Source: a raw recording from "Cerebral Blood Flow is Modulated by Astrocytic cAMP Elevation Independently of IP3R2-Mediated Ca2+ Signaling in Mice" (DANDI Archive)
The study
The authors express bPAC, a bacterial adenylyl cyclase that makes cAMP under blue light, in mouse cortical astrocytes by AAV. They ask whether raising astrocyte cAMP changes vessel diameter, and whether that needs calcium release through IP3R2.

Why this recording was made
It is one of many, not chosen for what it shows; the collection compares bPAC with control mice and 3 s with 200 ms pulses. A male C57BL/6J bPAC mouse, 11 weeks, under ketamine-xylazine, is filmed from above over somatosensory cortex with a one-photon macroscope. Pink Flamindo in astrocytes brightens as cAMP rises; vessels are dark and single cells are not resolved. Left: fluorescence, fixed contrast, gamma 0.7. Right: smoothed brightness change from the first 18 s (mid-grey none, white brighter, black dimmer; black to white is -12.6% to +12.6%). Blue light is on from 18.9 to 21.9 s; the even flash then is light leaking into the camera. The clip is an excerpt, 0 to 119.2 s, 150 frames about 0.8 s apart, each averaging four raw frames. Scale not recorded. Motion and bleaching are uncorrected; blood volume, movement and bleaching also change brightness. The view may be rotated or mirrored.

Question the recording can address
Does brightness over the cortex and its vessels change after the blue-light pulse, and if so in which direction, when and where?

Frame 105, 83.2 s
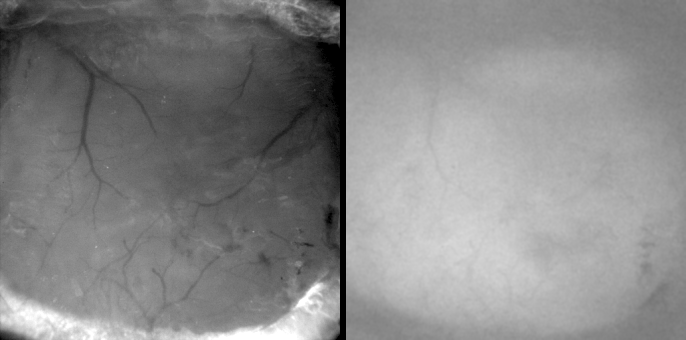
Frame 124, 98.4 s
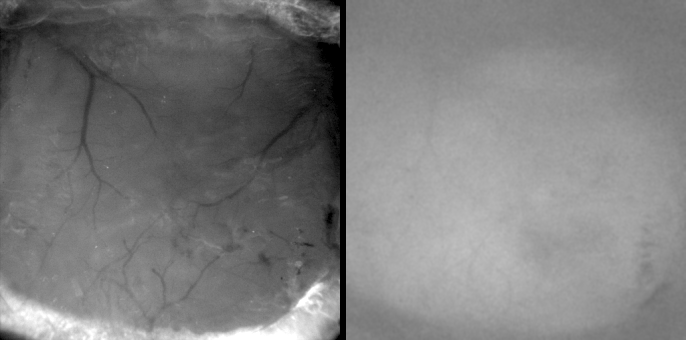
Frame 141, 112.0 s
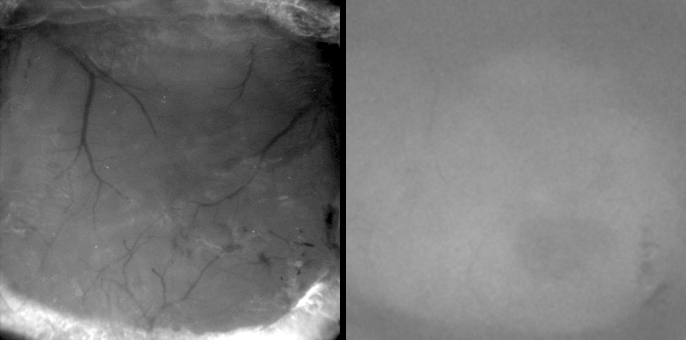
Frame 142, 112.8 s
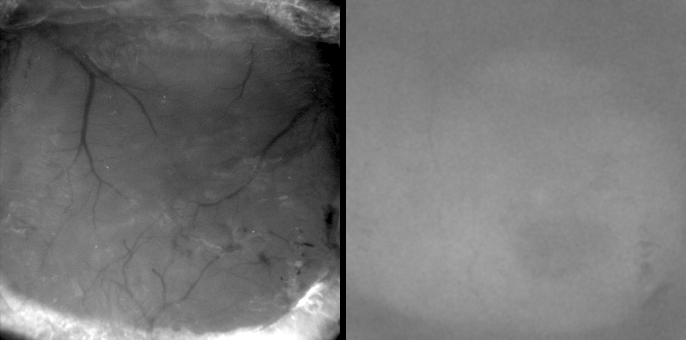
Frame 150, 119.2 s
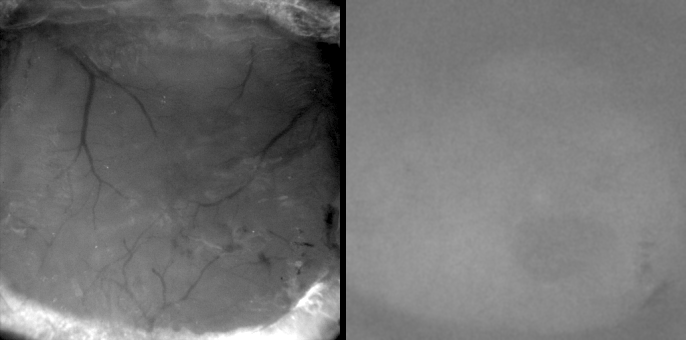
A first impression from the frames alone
Rounded tissue area loses its Pink Flamindo signal sooner than its neighbours and gains a clear edge late in the decay. Seen: a rounded area becomes distinct between about 88 and 105 s and persists to 119.2 s, about 0.8% of baseline below its ring, with only slight outward creep. The notes put its area average close to the ring soon after the light, so lower sensor expression alone does not explain a growing deficit. They also record the same area in this mouse after a 200 ms pulse, at a similar stage of decay. Inference: astrocytes there may have made less cAMP while the sensor was near saturation, or may clear it faster through phosphodiesterases. The smooth edge could mark an AAV injection focus, a gliotic patch or the shape of the illumination. A late capillary blood volume rise or an astrocyte pH change could look the same, because haemoglobin absorbs light and mApple-type sensors can be pH sensitive.

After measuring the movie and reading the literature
A cortex patch loses its cAMP signal early
In one mouse, after blue light makes astrocytes produce cAMP, one sharp-edged oval of cortex loses its cAMP signal sooner than its surroundings, in the same place in both of two recordings, for a reason these movies cannot settle.

Tests that could not be run or went against a clearance reading come first. There is no phosphodiesterase block, histology, haemoglobin channel or depth information. When the smooth dome of illumination is fitted, the patch is already low 1-3 s after the 200 ms pulse (logit -0.147, block SD 0.015), and most of the further deficit builds by 27-30 s, while cAMP is still being made. Steadily faster breakdown would instead keep widening the gap. The lag also grows too little with pulse length.

What is seen is firm but narrow: one oval in one mouse, in 2 of 2 recordings. In the main movie its brightness change relative to a ring goes from +0.33% at 23 s to -0.68% at 119 s, against pre-light noise of 0.015%. In the 200 ms recording the same oval is lowest near 49 s and is gone by 94 s, when the cAMP signal is over. The patch therefore follows the stage of the response and not clock time. It is absent at that position in 3 of 3 bPAC movies of other mice and in 1 of 1 control movie, which shows only a diffuse drift.

Processing is an unlikely cause. The clip is an excerpt with four raw frames averaged, resized and smoothed, with brightness referred to the first 18 s. Averaging and smoothing can blur an edge but not place an oval at the same tissue site in two recordings. Normalising to baseline could make a fixed pattern from uneven background, but such a pattern would scale with the signal, and this one changes sign. The excerpt does cut off the end of the 3 s decay, and the fixed 8-bit scale limits fine values. Motion is 0.0 px.

Sensor density alone is excluded, because dividing by the local plateau leaves the oval. Starting level alone is also insufficient: outside pixels matched for early occupancy stay higher than the oval in 10 of 10 bins in both recordings. Matched pixels lie further away, so this is not a clean test. Late slopes are about 10% steeper inside in most windows but nearly equal in one. I conclude that cAMP kinetics differ locally; less or briefer synthesis and faster loss are both open, and a mixture is likely.

The patch's nature is untested. Surface marks inside it make an injection or surgical injury plausible. The irregular mosaics in other bPAC movies are a different pattern and are not counted as repeats.

The source paper was not found; only its record was read. The nearest paper opened, PMC5544736, describes the sensor; a tissue patch with a different cAMP decay was not in the passages read.

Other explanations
1) Less or briefer cAMP synthesis (lower bPAC or less blue light): 40%. For: dome-corrected early deficit, about 14% lower on a simple-binding scale, growing mostly before 30 s; lag at three-quarters signal nearly equal for both pulses, 2.6 and 2.9 s. Against: raw early ratio is 1.00, own-normalised rise is identical to 21.6 s, and the matched test is 10 of 10; matched pixels are further away, so that test is not clean. 2) Faster clearance: 35%. For: matched test; late logit slopes about 10% steeper inside, -0.102 vs -0.090 /s (28-36 s, 200 ms) and -0.046 vs -0.042 /s (105-119 s, 3 s), although over 46-60 s the difference shrinks to -0.105 vs -0.102. Against: as above. 3) Different depth or mixture of expressing cells: 12%; one-photon light sums depths; not testable. 4) Local blood volume: 6%; no haemoglobin channel. Against: edge ignores vessels and the deficit is gone by 94 s in the 200 ms movie. 5) pH effect on the sensor: 4%, untested. 6) Instrument artefact: 3%. Against: no drift, no oval in the flash map, in 0 of 3 other bPAC movies or before light. Lower sensor expression alone is rejected: the plateau-normalised oval remains.

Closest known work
Nearest opened: PMC5544736 (passages), the Pink Flamindo paper. Same: sensor, astrocytes of mouse cortex in vivo, and photoactivated cyclase in cultured cells. Differs: in vivo cAMP raised by drugs, two-photon single cells; no tissue patch with different decay in the passages read. Left as new: a fixed tissue-scale patch that stands out in the decay. PMC6981284 (passages): Pink Flamindo in cortical astrocytes, noradrenaline-driven; no such patches in passages read. PMC12554215 (passages): a red-light cyclase in cortical astrocytes; no spatial decay in passages read. PMC9858506 (not opened; abstract opening): cAMP heterogeneity across the heart; different organ. PMC10487464 (not opened; abstract opening): astrocyte calcium and blood flow, not cAMP decay.

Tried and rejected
Motion (0.0 px). Display clipping of the change panel (5% of pixels or fewer at 22 s; plateau windows start later). Bleaching: with and without drift correction the matched result holds. Fixed illumination shape. Sensor density alone. Outward creep. Rejected from my own first draft: that equal early signal rules out less synthesis, because the dome-corrected test finds an early deficit. Not possible here: PDE block, histology, haemoglobin imaging, beam profile, depth. Baseline fluorescence alone gives no disc.

